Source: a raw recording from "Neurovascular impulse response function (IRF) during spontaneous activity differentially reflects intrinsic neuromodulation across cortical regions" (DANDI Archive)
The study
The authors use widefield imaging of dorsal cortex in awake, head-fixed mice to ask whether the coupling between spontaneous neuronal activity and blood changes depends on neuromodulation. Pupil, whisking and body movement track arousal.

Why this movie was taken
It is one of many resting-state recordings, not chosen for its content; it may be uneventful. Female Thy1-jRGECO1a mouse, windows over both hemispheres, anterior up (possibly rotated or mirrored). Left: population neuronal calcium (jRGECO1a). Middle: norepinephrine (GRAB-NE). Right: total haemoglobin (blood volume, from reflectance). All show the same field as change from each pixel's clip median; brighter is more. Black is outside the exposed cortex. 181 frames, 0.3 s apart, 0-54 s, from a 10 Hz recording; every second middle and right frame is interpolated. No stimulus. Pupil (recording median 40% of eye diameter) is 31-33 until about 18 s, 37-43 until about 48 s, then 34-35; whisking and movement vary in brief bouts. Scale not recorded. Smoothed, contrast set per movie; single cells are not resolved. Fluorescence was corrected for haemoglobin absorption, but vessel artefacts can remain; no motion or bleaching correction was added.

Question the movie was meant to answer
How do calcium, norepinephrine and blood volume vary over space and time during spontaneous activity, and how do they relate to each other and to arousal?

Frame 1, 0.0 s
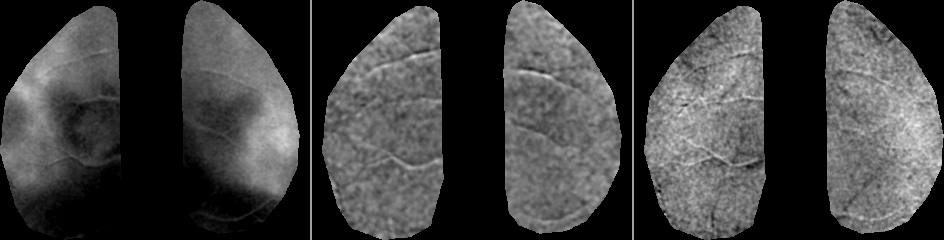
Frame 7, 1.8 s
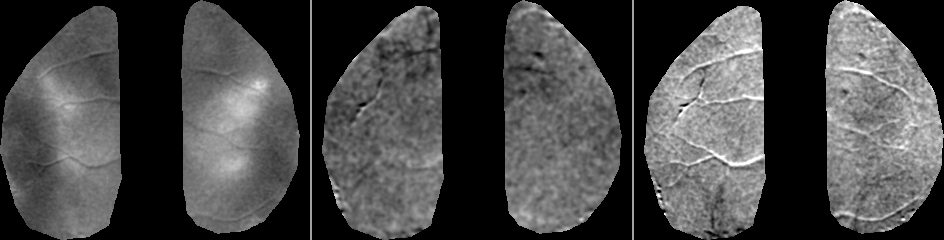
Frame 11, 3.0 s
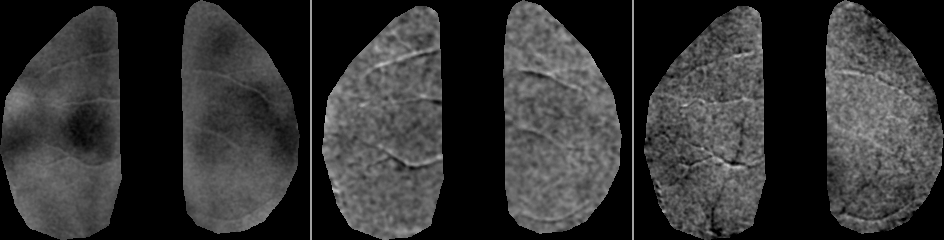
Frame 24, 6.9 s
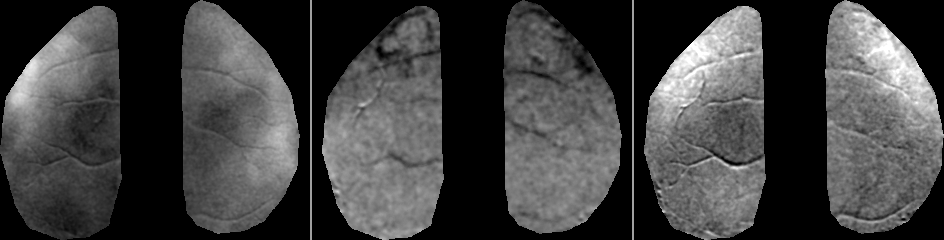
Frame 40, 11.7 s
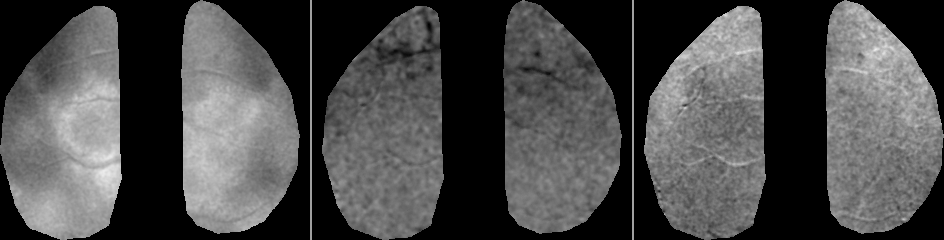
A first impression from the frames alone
The crescent around the medial patch swings both ways, becoming a dark ring in troughs and a bright ring in bursts, while the patch can act alone. Seen: the rim is brighter than the patch at 11.7, 19.8, 34.2, 40.2 and 54.0 s. The same rim is darker than the patch at 0.0 s (nearly complete dark ring), 16.8 s (thin dark crescent) and 44.7 s (black bands along the patch edges during the field-wide low). The patch stands above suppressed cortex lateral to it at 38.4 and 43.2 s. The notes describe a quieter patch with an active rim, but not this sign reversal. Inference: the rim is probably a population with larger synchronous swings, such as a limb or trunk map area with strong thalamic drive, around a more weakly recruited area. A lower indicator gain in the patch could explain the two ring polarities, but not activity in the patch alone.

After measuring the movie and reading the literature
A cortical patch quieter than its active border
In one of two recordings of one mouse, a round patch of cortex swings less than the crescent bordering it, so the crescent looks bright in bursts and partly dark in lulls; the other recording shows no such crescent, and the cause is untested.

What the claim needs most could not be tested: raw baseline images, complete runs, a limb map or atlas registration. One test came out against it. The patch is not an unusually independent unit in this recording: its surroundings predict it as well as they predict an average site (52nd percentile of 375 sites).

What is seen is narrower. In the left hemisphere of this clip, a crescent of cortex varies more (2.50% dF/F) than the medial patch it borders (1.97%) and than lateral cortex (1.75%). It rises above both neighbours in 45 of 181 frames and falls below both in 32, with the patch moving the same way about 90% of the time. The bright rings hold. The dark rings are partial: at 0.0, 16.8 and 44.7 s darkness is mostly anterior and anterolateral, and 43.2 s is a smooth gradient. Motion explains about 1% and clipping does not produce the effect. A zero-lag correlation with the norepinephrine panel (r = 0.47) has a small slope, but some crosstalk is possible.

The reversal is what unequal amplitude does: a shared swing 1.4 times larger in the crescent looks bright in bursts and dark in lulls. It is not evidence of a special ring population. The traces are still not exact copies, because the crescent also follows lateral cortex.

The second recording of this mouse, registered by vessels, lacks the crescent: crescent/patch ratio 0.98, against 1.25 here, with non-overlapping bootstrap intervals. No other mouse (0 of 3) nor the opposite hemisphere clearly shows it. A permanently dim patch is thus unlikely. Medial and anterolateral components appear in both recordings without seeding, but the medial one is wider than the disc and does not trace its edge.

Two causes remain. I slightly favour overlapping neighbouring areas with unequal shares of common activity (about 50%); a temporary change in calcium gain or window clarity over the patch is close behind (about 35%). Norepinephrine, haemoglobin and noise maps show no matching edge, which speaks mildly against the second. Limb or trunk identity is guesswork.

The averaging and excerpting matter: smoothing, median subtraction and a 54 s excerpt cannot create both polarities, but an excerpt with particular behaviour could make the amplitude ratio differ between recordings.

The nearest paper I opened separates lower- and upper-limb components and finds stable maps across sessions, including in a jRGECO1a mouse (PMC7179949). What is left is one crescent, in one of two recordings of one mouse. The source paper was not found.

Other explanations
A. Recording-specific change of calcium gain or red background in the patch (window tissue, focus, local indicator change), about 35%. For: sharp C-shaped PC1 map here and none in the second recording; ratio difference robust to clipping, to registration shift and to leaving out events above 4% (1.39 against 1.07); disc edge not found as an unseeded component edge. Against: GRAB and HbT amplitudes and noise have no sharp matching step, though noise is only a proxy for brightness; fine texture is not lost (vessel-contaminated). Needs raw baseline images.
B. Permanently low expression or fixed optics in the patch, about 5%. Against: ratio about 1.0 in the second recording.
C. Motion or haemoglobin-correction residue, about 4%. For: vessels bound the patch; zero-lag GRAB r 0.47. Against: motion proxy 1%, GRAB slope 0.07.
D. Display scaling, clipping or median subtraction, about 1%. Against: unclipped ratio 1.36; subtraction shifts the difference by about 0.07.
E. A distinct ring-shaped population, about 5%. Against: dark and bright shapes differ; no crescent in the second recording or at the contralateral homologue.

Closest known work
PMC7179949 (LocaNMF; opened, passages read) is nearest. Same: widefield calcium, including a jRGECO1a mouse, decomposed into localized components; lower-limb and upper-limb somatosensory components that SVD merges; localized maps stable across sessions while SVD maps are not. Different: no high-amplitude crescent or polarity reversal in the passages read. Left as new: only that, in one mouse, a sharp crescent of larger amplitude is present in one recording and absent in another.
PMC11177117 (opened, passages read): similar two-colour jRGECO1a/GRAB system; uneven absolute brightness, said not to affect relative change; no photoswitching under its normal blue light. No rim/patch in passages read.
PMC7647397 (opened, passages read): scattering mixes neighbouring areas in widefield fluorescence. No such pattern in passages read.
PMC6181368 (opened, passages read): Thy1-jRGECO1a regional expression and lysosomal background. No such patch in passages read.
PMC5328594 and PMC6814845: not opened, openings only.

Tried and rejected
My first draft called the patch a discrete functional unit because seeded residual and patch-dominant averages give a blob at the disc. That is circular: any seed gives a blob, and the frames were chosen by patch > rim. An unseeded control was run: patch independence is at the 52nd percentile here (absolute residual 59th), and the 85th (absolute 95th) in the second recording, so the claim is dropped. 13 patch-dominant frames in the second recording (e.g. 8.7 against 6.1 and 4.7% at frame 105) remain suggestive, not decisive.
Generic ring-SD scan did not discriminate (1.01-1.16 everywhere). Lateral-crescent scan is only moderately selective. Fine-texture test inconclusive (vessels). First GRAB/HbT comparison used wrong panel offsets and was redone. ROIs were chosen from this movie, so the ratio here is selected; no independent clip of the same run exists, but both halves of the clip show it (1.23 and 1.30). Mutant-sensor movie has no calcium panel, not opened.

